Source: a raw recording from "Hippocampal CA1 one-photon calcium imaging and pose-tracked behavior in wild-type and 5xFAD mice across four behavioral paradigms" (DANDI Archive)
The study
A collection of miniscope recordings from dorsal hippocampal CA1 of freely moving wild-type and 5xFAD (Alzheimer's model) mice in open fields and a contextual fear task, some with saline or the NMDA-receptor blocker MK-801, for asking how CA1 cells represent place, movement, objects and context.

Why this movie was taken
It is one of many routine sessions, not chosen for its content. Mouse F08, a male 5xFAD aged 11 months, is on its first 5-min exposure to the chamber, a week before any shock or injection in this task. Neurons express GCaMP6s (brighter when calcium rises), imaged one-photon through a GRIN lens. Left: fluorescence, fixed contrast. Right: local dF/F above each pixel's 30th percentile, diffuse background removed, black 0 to white +23.3%; field-wide changes show only on the left. The clip covers 59.43 s from 209 s into the session: 178 frames, about 0.34 s apart, each averaging 10 raw frames, so fast events are blurred. Motion-corrected; 2.5 µm per pixel. The mouse is not shown. Video scoring gives freezing at 11.0-12.4, 24.9-26.0, 33.1-34.2 and 36.9-38.3 s; the motion index is highest around 16-18 and 50-52 s.

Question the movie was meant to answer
Which CA1 cells change in calcium while the mouse explores a new chamber, when, and is there any relation to movement or freezing?

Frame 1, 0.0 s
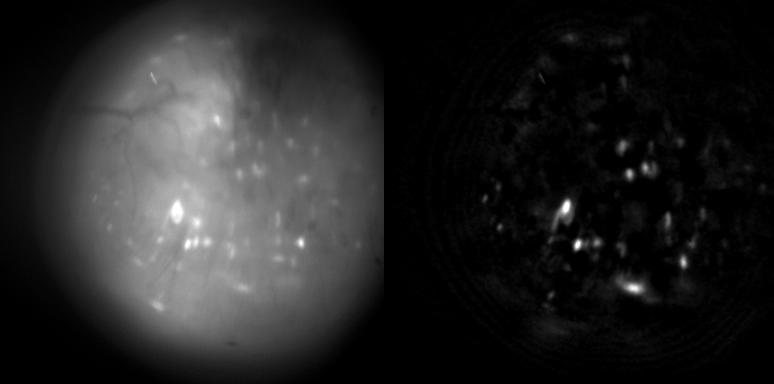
Dorsal CA1 is a sheet of pyramidal cells, with scattered interneurons, that combines entorhinal and CA3 input. In other studies, its pyramidal cells typically fire sparsely, many in particular places, and different subsets become active as a mouse moves. Each burst opens voltage-gated calcium channels and NMDA receptors, and GCaMP6s reports the resulting calcium, decaying over a second or more after firing stops. The experiment asks which cells take part while the mouse explores a new chamber, before the chamber has any link to shock. At 11 months, 5xFAD hippocampus usually carries amyloid and altered excitability, but neither can be judged here.

At the start, a small, scattered subset of cells holds calcium above its own baseline: roughly a dozen compact somata stand out in dF/F while most of the field stays dark. One of the strongest has a tapering tail, probably a dendrite or an overlapping neighbour. The bright patch near the lower edge is broader, so it may be an out-of-focus cell or several together. Some cells that are bright in raw fluorescence are silent in dF/F, which suggests high indicator content or resting calcium rather than current activity. Branching vessels cross the tissue, absorbing light. Freezing is not scored now, but one frame cannot link activity to behaviour.

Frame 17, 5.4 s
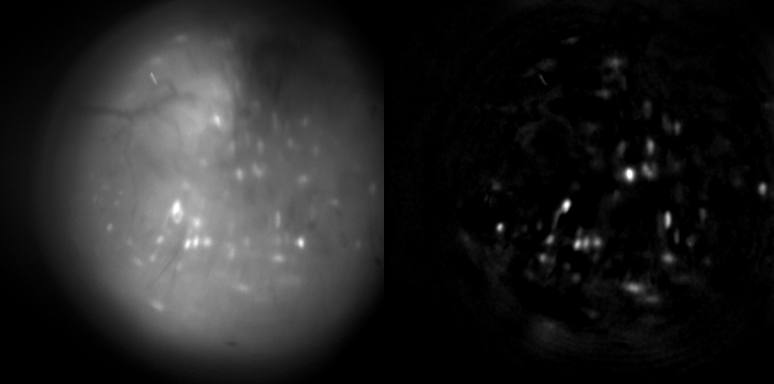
Activity is passing between CA1 cells rather than rising across the sheet: some are winding down as others become active. The broad source near the lower edge fades gradually over the whole interval, and a compact cell to its right falls back within about 3 s, as expected when firing stops and calcium is pumped out while GCaMP6s slowly unbinds it. Meanwhile an elongated cell right of centre jumps by 1.7 s, dips at 3.7 s and recovers at 4.4 s, probably reflecting separate bursts. A central cell that was already active from the start steps up at about 4 s, and a small cell toward the left brightens between 4.0 and 4.7 s, so these cells do not share one onset.

The tailed cell's bright upper end and thin tail stay strong, dipping only slightly at 5 s, while its rounded shoulder vanishes after about 3 s. The two parts therefore change independently, which fits two overlapping cells, one of them with the tail as its process.

No freezing is scored here, so this turnover occurs without a freezing transition; place input is possible, but position is unknown.

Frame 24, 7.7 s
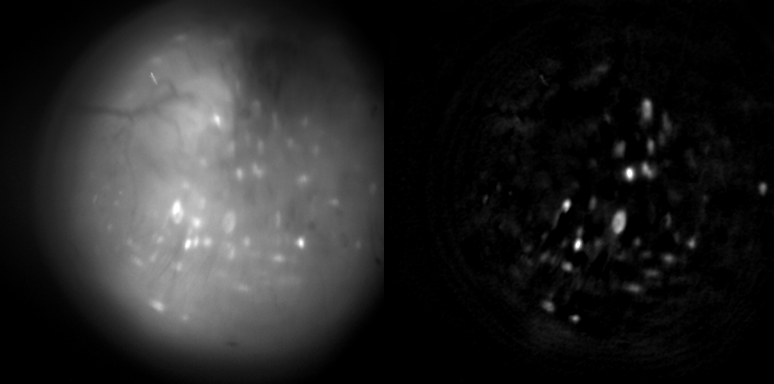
A large oval cell below centre switches on abruptly: it is absent at 7.4 s and strong in both raw fluorescence and dF/F by 7.7 s. An onset within one averaged frame suggests a burst of spikes opening voltage-gated calcium channels. Faint streaks run from its lower end, perhaps proximal dendrites filling with calcium. It is clearly larger than most active somata, so it could be a well-focused pyramidal cell, a large interneuron or overlapping cells; size alone cannot decide.

Elsewhere turnover continues. In a row of three adjacent cells, the leftmost brightens by 5.7 s and stays active while the other two fade, so close neighbours are not firing as a unit. The small cell toward the left and the elongated cell right of centre decline over 1–2 s, whereas the central cell stays bright, probably through repeated firing. A cell near the lower left rises from about 7.1 s.

No freezing is scored, so these changes again need no freezing transition.

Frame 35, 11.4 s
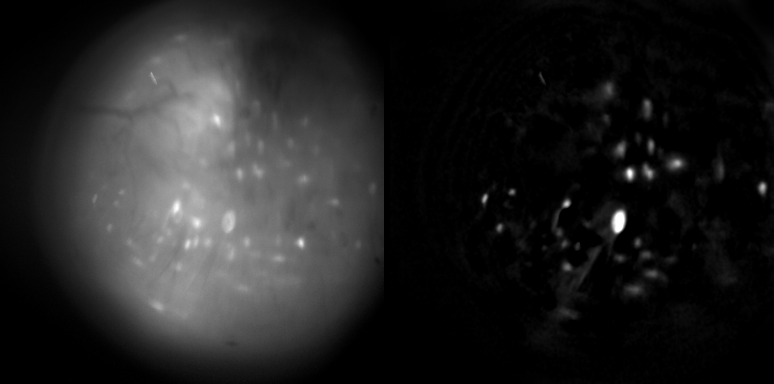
The large oval cell fires again, much harder than before. Its calcium falls from 8.4 to 10.1 s, begins to rise by 10.7 s and reaches the top of the dF/F scale by 11.4 s, probably as a strong burst adds calcium faster than it can be cleared. The streaks at its lower end brighten and lengthen with it, strengthening the idea that they are its own processes. CA1 pyramidal dendrites run mainly across the cell layer, so long in-plane processes would suit an interneuron, though tilted tissue or overlapping fibres could explain them.

Other cells change on their own schedules. The leftmost of the row of three fades by 10.7 s, small cells at the left margin become active from about 9.1 s, and one beside the still-bright central cell appears at 10.7 s.

Freezing is scored from 11.0 s, but the oval cell's rise starts before that. The surge spans the transition, and one coincidence cannot establish a link.

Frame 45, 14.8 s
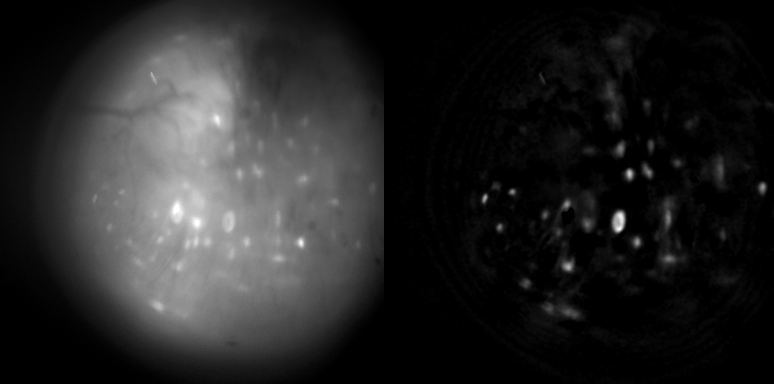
The large oval cell keeps firing through the scored freeze and after it ends at 12.4 s, arguing against a response confined to freezing. Its calcium sags by 13.1 s, jumps back within one averaged frame at 13.4 s, probably with another burst, and then wanes by 14.8 s. The streaks fade and return with it, strengthening the case that they are its processes. As it dims, a bright rim around a darker centre appears, as expected if GCaMP6s is largely excluded from the nucleus; this favours one large soma over overlapping cells.

Turnover continues elsewhere. The cell that appeared beside the central cell at 10.7 s fades, fires again briefly at 14.1 s and is weak by 14.8 s. The elongated cell to the oval cell's right, the one that burst in the first 5 s and was silent through the freeze, switches on again from 14.4 s, about 2 s after freezing ended.

Raw fluorescence is low across the whole field around the end of the freeze and recovers steadily to 14.8 s, as the motion index climbs from about 80 to over 300. Shared neuropil calcium could rise with movement, but a focus or blood-volume change could too.

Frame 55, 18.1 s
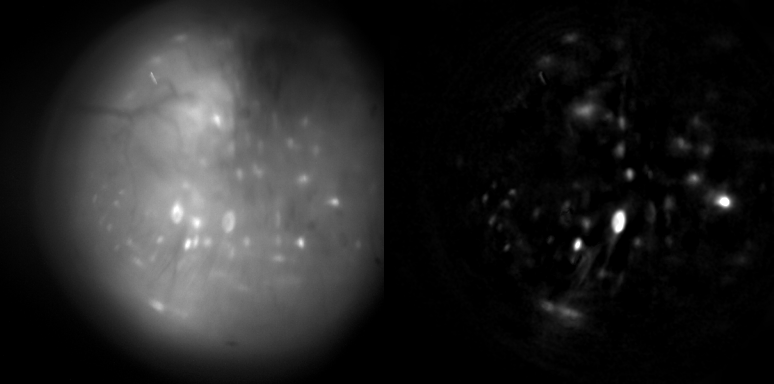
The period of strong movement recruits a few CA1 cells rather than the whole population. By 17.1 s, two widely separated cells have switched on: the leftmost of the row of three, which is firing again, and a compact cell near the right edge that reaches the top of the scale by 17.5 s. The leftmost row cell jumps within a frame or two, as in a burst, whereas the right-edge cell climbs smoothly in raw fluorescence for about 2 s, from 15.8 to 18.1 s, suggesting a more gradual build-up. Shared input related to movement or place could explain their similar timing, but so could chance.

Over the same period the large oval cell does the opposite: its calcium drains steadily until 17.5 s, keeping the rim-and-dark-centre pattern. It then surges close to saturation by 18.1 s, and its lower streaks return, again supporting the view that they are its processes. Its two biggest surges now fall around a freeze onset and during sustained movement, so neither state alone explains its firing.

The elongated cell to its right peaks around 15.4–16.5 s and fades, while the central cell stays active but slowly dims.

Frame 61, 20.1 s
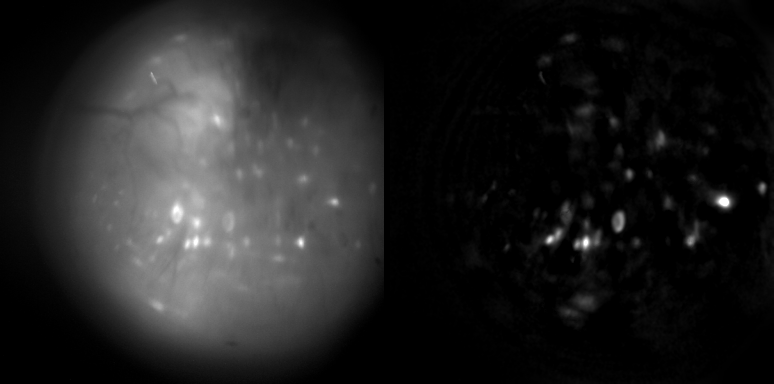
While the mouse keeps moving, below its 16–18 s peak but well above its resting level, CA1 activity passes to a different small set of cells. The large oval cell stops firing hard after its surge: its calcium falls smoothly over about 2 s and the rim with a darker centre returns. Its lower streak vanishes by 18.8 s while the soma is still bright, as expected if thin processes, with more membrane per volume, clear calcium faster. A fan of streaks closer to the row of three fades too, but it may belong to other cells.

Within that row, the leftmost cell winds down from 18.5 s while the middle one climbs from 18.8 s and dominates by 20.1 s, a handover that again shows neighbours firing independently. By 19.8 s, cells to the row's left and a cell at lower right with a short process have also switched on. Their near-shared onset could reflect common input or chance; a faint crescent at the field's left edge hints at a small focus shift, so weaker changes are uncertain.

The compact cell near the right edge stays saturated after the movement peak has passed.

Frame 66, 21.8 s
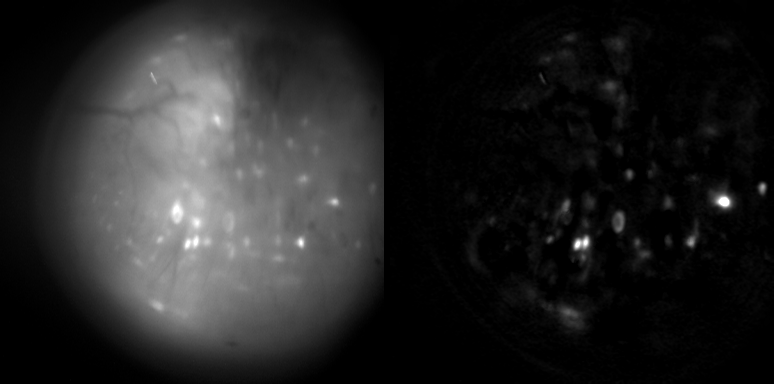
The leftmost and middle cells of the row of three now fire together, after passing activity between them earlier. The middle cell dims slightly from 20.5 to 21.5 s while the leftmost gains on it. Both then brighten sharply by 21.8 s as two separate peaks, probably from near-simultaneous bursts. This qualifies the earlier reading of independent neighbours: they can share drive at some moments, although chance or a focus change could also align them.

The cells to the row's left switch off over the same interval, fading steadily from 20.5 s as calcium is cleared, so the joint rise is not a general increase. The large oval cell fades only slowly, more slowly than after its surge, perhaps because weak firing continues. The compact cell near the right edge stays saturated.

By 21.8 s the left-edge crescent strengthens and raw fluorescence rises broadly, with vessel outlines appearing in dF/F. A focus or blood-volume change is likely, so faint diffuse signals are weak evidence of firing. No freezing is scored.

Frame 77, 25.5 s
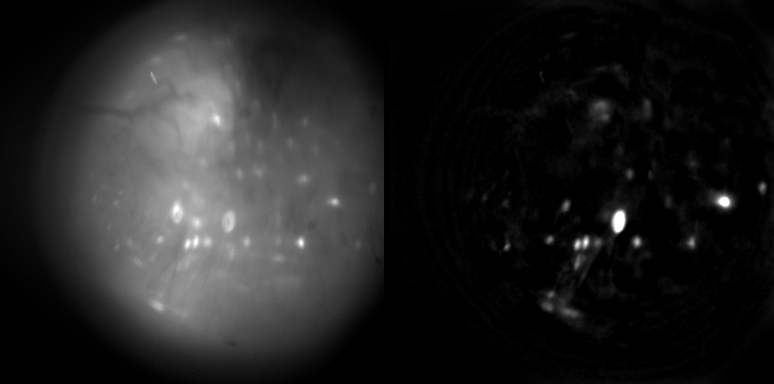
The large oval cell surges a third time, again just before a freeze. It stays low to 23.5 s, nearly doubles at 23.9 s and saturates by 24.8 s, just before freezing is scored at 24.9 s. Over the same seconds the motion index drops from about 470 to 50. This matches the order at 11 s, so it may fire as the mouse slows or stops; but the 18.1 s surge came while the mouse was still moving, and its 7.7 s onset had no freeze. Some CA1 interneurons elsewhere are more active during immobility, but two freezes prove little.

Fine streaks light up with it, running from its lower end toward the lower-left patch. Those below the row of three brighten too, so my earlier guess that they belong to other cells is less certain.

A tailed cell above the row peaks at 23.2–24.2 s, its tail bright, then fades before the freeze as its calcium clears. High in the field, another cell flares briefly at 22.2–22.5 s. The leftmost row cell subsides slowly, while the middle one fades and then brightens again during the freeze, as does the cell to the row's right. The cell near the right edge stays saturated.

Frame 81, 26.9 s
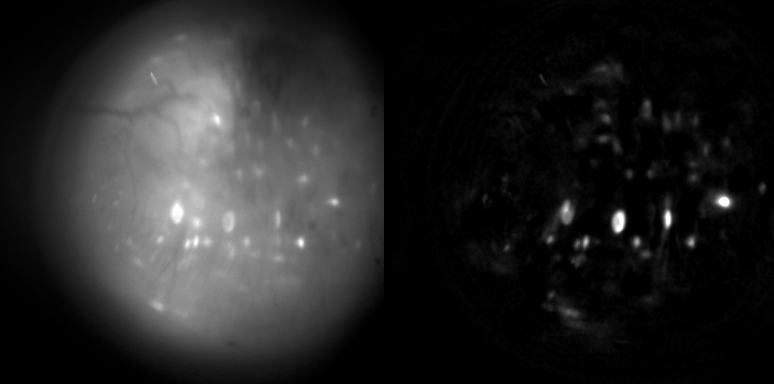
As the scored freeze ends at 26.0 s, two other cells take over from the large oval cell. A narrow spindle-shaped cell to its right, nearly silent through the freeze and faint at 26.2 s, is strong in raw fluorescence and dF/F by 26.5 s and brighter still at 26.9 s. Fine streaks below it appear with the soma, probably its dendrites filling with calcium during a burst. It lies where the elongated cell burst in the first 5 s and again at 14–16 s, so it is the same one, a cell that fires repeatedly. A large cell above the row of three, at the site of the tailed cell seen before the freeze, climbs from a faint rim at 26.2 s to a filled soma, and the tail reappears.

The oval cell stays saturated past the freeze, then starts to dim, its darker centre returning. Its streaks fade first, again fitting faster clearance in thin processes. The row also dims.

Resumed movement could recruit the new pair, and the spindle-shaped cell's silence in both freezes so far makes that worth testing, but place or chance would serve as well. Faint spots in the upper right are weaker evidence, because a ring at the left hints at a focus change.

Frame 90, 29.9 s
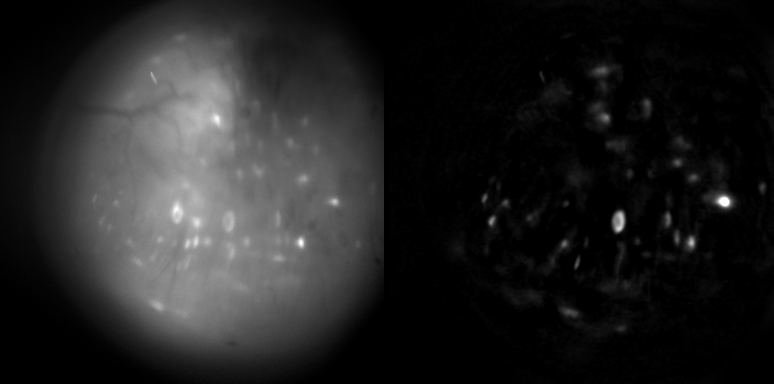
CA1 activity moves on again, this time with no freezing scored. The tailed cell above the row of three stays active to 28.2 s, weakens by 28.9 s and is nearly silent by 29.5 s as calcium is cleared. Its bright upper end and tail outshine a dimmer rounded body, again suggesting two overlapping cells. The spindle-shaped cell drops quickly, partly recovers by 28.5 s, probably with another burst, then fades as a small neighbour to its lower right switches on.

The large oval cell stays strong long after the freeze and brightens slightly at 28.5 s with the spindle-shaped cell. It then dims from 28.9 s, its darker centre returning. A streak below it grows clearer at 29.5–29.9 s while the soma fades. That does not fit my account of processes filling and clearing with the soma, so this streak may belong to another cell.

Several small cells at the left margin appear together by 29.5–29.9 s. They also sharpen in raw fluorescence, so a focus shift could mimic or exaggerate shared recruitment. The cell near the right edge remains saturated.

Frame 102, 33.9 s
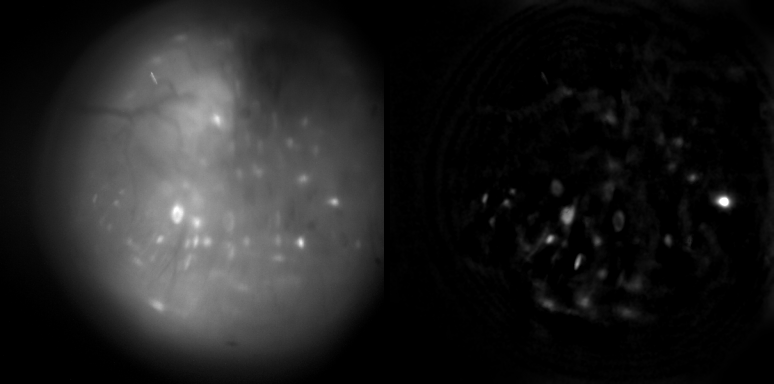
The large oval cell does not surge before this freeze. Its calcium declines through the interval, and its dark-centred rim is faint by 33.9 s, with freezing scored from 33.1 s. This weakens my suggestion that it fires whenever the mouse slows or stops; its two earlier pre-freeze surges may reflect place, another shared input or chance.

Other cells burst on their own schedules. The spindle-shaped cell fires again by 30.6 s, its long lower process filling with it, then fades by 33.2 s. The large cell above the row of three switches on by 31.2 s with streaks extending downward. The streaks clear by 31.9 s, before the soma, as expected for thin processes. The soma weakens to 33.2 s and rebounds during the freeze, alongside a cell to the row's left; a slender cell below the row is already strong by 33.2 s. Immobility could contribute, but vessel outlines suggest a focus or blood-volume change may exaggerate this late recruitment.

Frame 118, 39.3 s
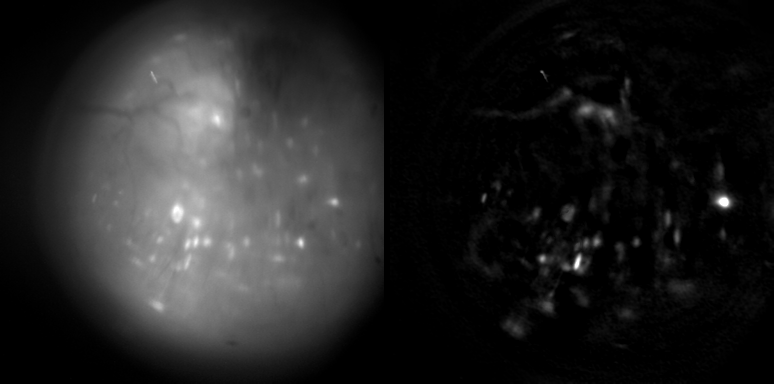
A cluster of small cells around the row of three takes over as the large oval cell falls silent. The oval cell's rim fades by 36.6 s and stays absent through the 36.9–38.3 s freeze, a second freeze without a surge, further weakening my idea of firing near stops. The row's middle and right cells strengthen by 35.6 s, and the left one joins by 37.6 s. The slender cell below is strong by 36.6 s, with a thin process below it. This recruitment starts before freezing, so freezing did not trigger it. A cell to the row's right is active at 34.6–34.9 s and again at 37.6–38.3 s.

The spindle-shaped cell bursts once more between the two freezes, at 35.9 s, and is silent again by 37.6 s. The large cell above the row also vanishes during this freeze and returns faintly by 38.9 s, although it had rebounded in the last one. Vessel outlines strengthen, so a focus shift may exaggerate the contrast.

The cell near the right edge has stayed saturated for about 22 s. Its raw fluorescence is also almost flat, varying by only a few percent, so no separate bursts show. That is too long for one burst's decay: steady firing near the indicator's ceiling is one explanation, but the promoter used here is not neuron-specific (PMC8426581), so a glial calcium rise is another.

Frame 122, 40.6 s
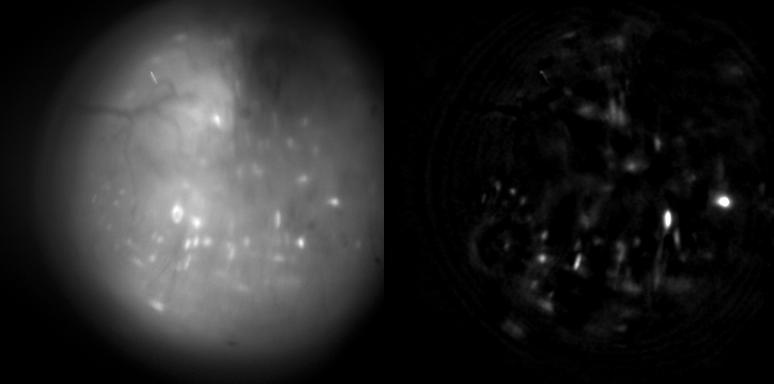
The spindle-shaped cell bursts again, about 1 s after the freeze ended and as the mouse starts its next strong movement (the motion index reaches about 660 over 40–42 s). Its soma is weak at 39.3 s, strong by 39.6 s and near saturation from 40.0 s, in step with a rise in raw fluorescence. The streaks below brighten with it and converge on its lower end, strengthening the view that they are its processes. Its neighbour to the lower right stays fairly steady, so the burst is not shared by the adjacent cell.

The row's right cell winds down, as expected when calcium clearance outpaces weaker firing. The slender cell below it holds to 40.0 s and only then fades. The large cell above the row disappears by 40.3 s, while a compact cell farther up and to the right appears.

The spindle-shaped cell has now been silent or fading in all four freezes, and it also fired soon after the 26.0 s freeze offset. Suppression during immobility is possible, but its 30.6 s burst followed no recent freeze, so a link remains tentative. Vessel outlines fade and the left-edge ring returns by 40.6 s, so the sharper left-margin cells may reflect a focus shift; the whole field also brightens as movement begins.

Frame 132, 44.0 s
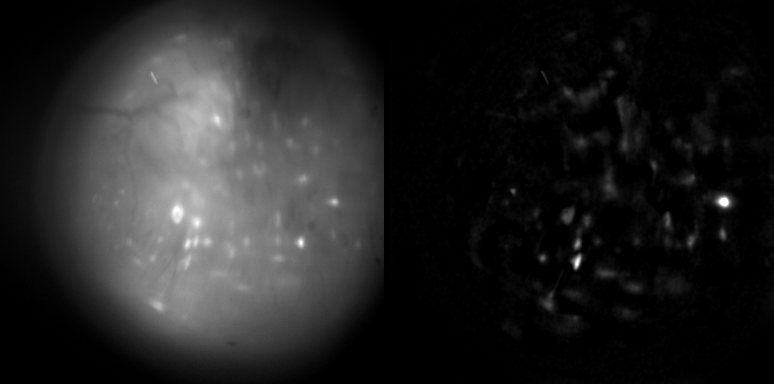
CA1 activity changes hands during strong movement, scored over 40–44 s, again cell by cell rather than all together. The spindle-shaped cell winds down: its soma falls steadily from 41.6 s and is weak by 44.0 s, while its lower streaks fade sooner, as expected if thin processes clear calcium faster.

High in the field, a cell bursts abruptly by 42.0–42.3 s, brightening in raw fluorescence as well as dF/F, then decays within about 2 s. Diffuse streaks there beforehand could be weaker firing or out-of-focus fibres. The leftmost cell of the row of three switches on at 42.0 s and the lower-right cell at 42.3–42.6 s, so three well-separated cells join within about half a second, through shared input or chance. The leftmost cell then dims as the slender cell below strengthens by 43.6–44.0 s, another handover between neighbours.

The large cell above the row of three returns modestly at 43.3 s, with a process running toward the lower-left patch. It fades by 44.0 s, probably after a brief, weaker burst. The oval cell beside it stays silent. Left-margin cells fade with the edge ring, while vessel outlines return, so a focus shift may contribute to the weaker changes.

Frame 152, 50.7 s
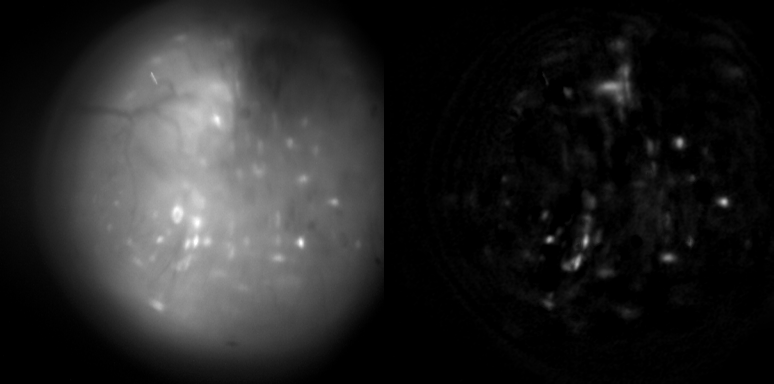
Before the next bout of strong movement (50–52 s), CA1 changes over again, and the cell near the right edge finally winds down. Its raw fluorescence starts to fall by about 45 s and has lost roughly half of its rise by 50.7 s. A decline this smooth and slow far outlasts GCaMP6s decay, so calcium itself must be falling gradually, as sustained firing slackens or, if it is a glial cell, as a slow calcium rise ends. It switched on during the first vigorous bout but fades going into this one, so movement alone does not explain it.

The slender cell below the row gives its strongest burst so far at 45.7–46.3 s, filling a wider patch, so an overlapping neighbour may join it. The spindle-shaped cell bursts by 46.3 s and briefly again at 48.0 s, then decays. The large cell above the row of three fills by 46.3 s, holds to 48.3 s and is nearly gone by 49.7 s. A compact cell in the upper right joins by 47.3 s, then cells below the spindle and left of the row by 48.3 s, all before the scored movement peak. Within the row, activity passes from right cell to middle.

Broad upper patches shift as vessel outlines come and go, so focus or blood volume could explain them better than firing.

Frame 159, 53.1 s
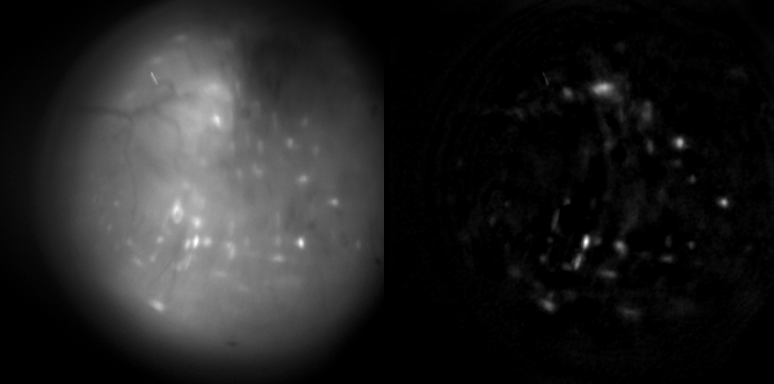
Vigorous movement again comes with selective turnover rather than a population-wide rise. Within the row of three, the right cell brightens by 51.4–51.7 s and fades by 53.1 s, while the middle cell dims slightly and then jumps at 53.1 s, just after the scored movement peak, probably with a fresh burst. The cell to the row's left and one at lower right decline over the same 2 s as calcium is cleared, and a small cell to the row's right appears at 53.1 s. The compact upper-right cell stays bright throughout, and the cell near the right edge is weaker but still above baseline. Such mixed responses fit cell-specific input, perhaps place, better than a common movement signal.

High in the field, a broad patch fades by 52.4 s and a tighter source replaces it at 52.7 s. That could be a cell firing, but a vessel outline appears alongside, so focus or blood volume may contribute. A thin streak beside the ring-shaped cell is similarly uncertain, because that cell's raw outline changes too.

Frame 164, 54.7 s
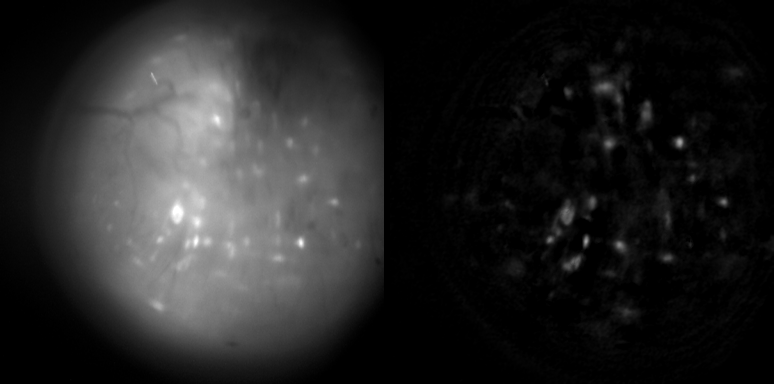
The large ring-shaped cell up and left of the row of three bursts while the mouse is still moving, after the 50–52 s peak. Its rim and one flank show at 53.4 s, and its soma fills by 53.7 s, brightening in raw fluorescence too. A process reaching toward the lower left lights up with it, then fades by 54.4 s while the soma dims more slowly back to a dark-centred rim, as expected if thin processes clear calcium faster. The uncertain streak at 53.1 s was therefore probably the start of this burst. This is the site of the tailed cell active at the start and of the large cell seen at 31–36 and 46–48 s, not the oval cell, which lies to the row's right and stays nearly silent. Here the tailed upper part and the ring-shaped body fill together, although earlier each was active without the other, so two overlapping cells remain likely.

A small cell to its right switches on by 53.4 s, perhaps sharing input. The row's middle cell meanwhile declines, as does the lower-left patch, while the compact upper-right cell holds. A source high in the field emerges by 54.7 s, but vessel outlines nearby leave focus or blood volume possible.

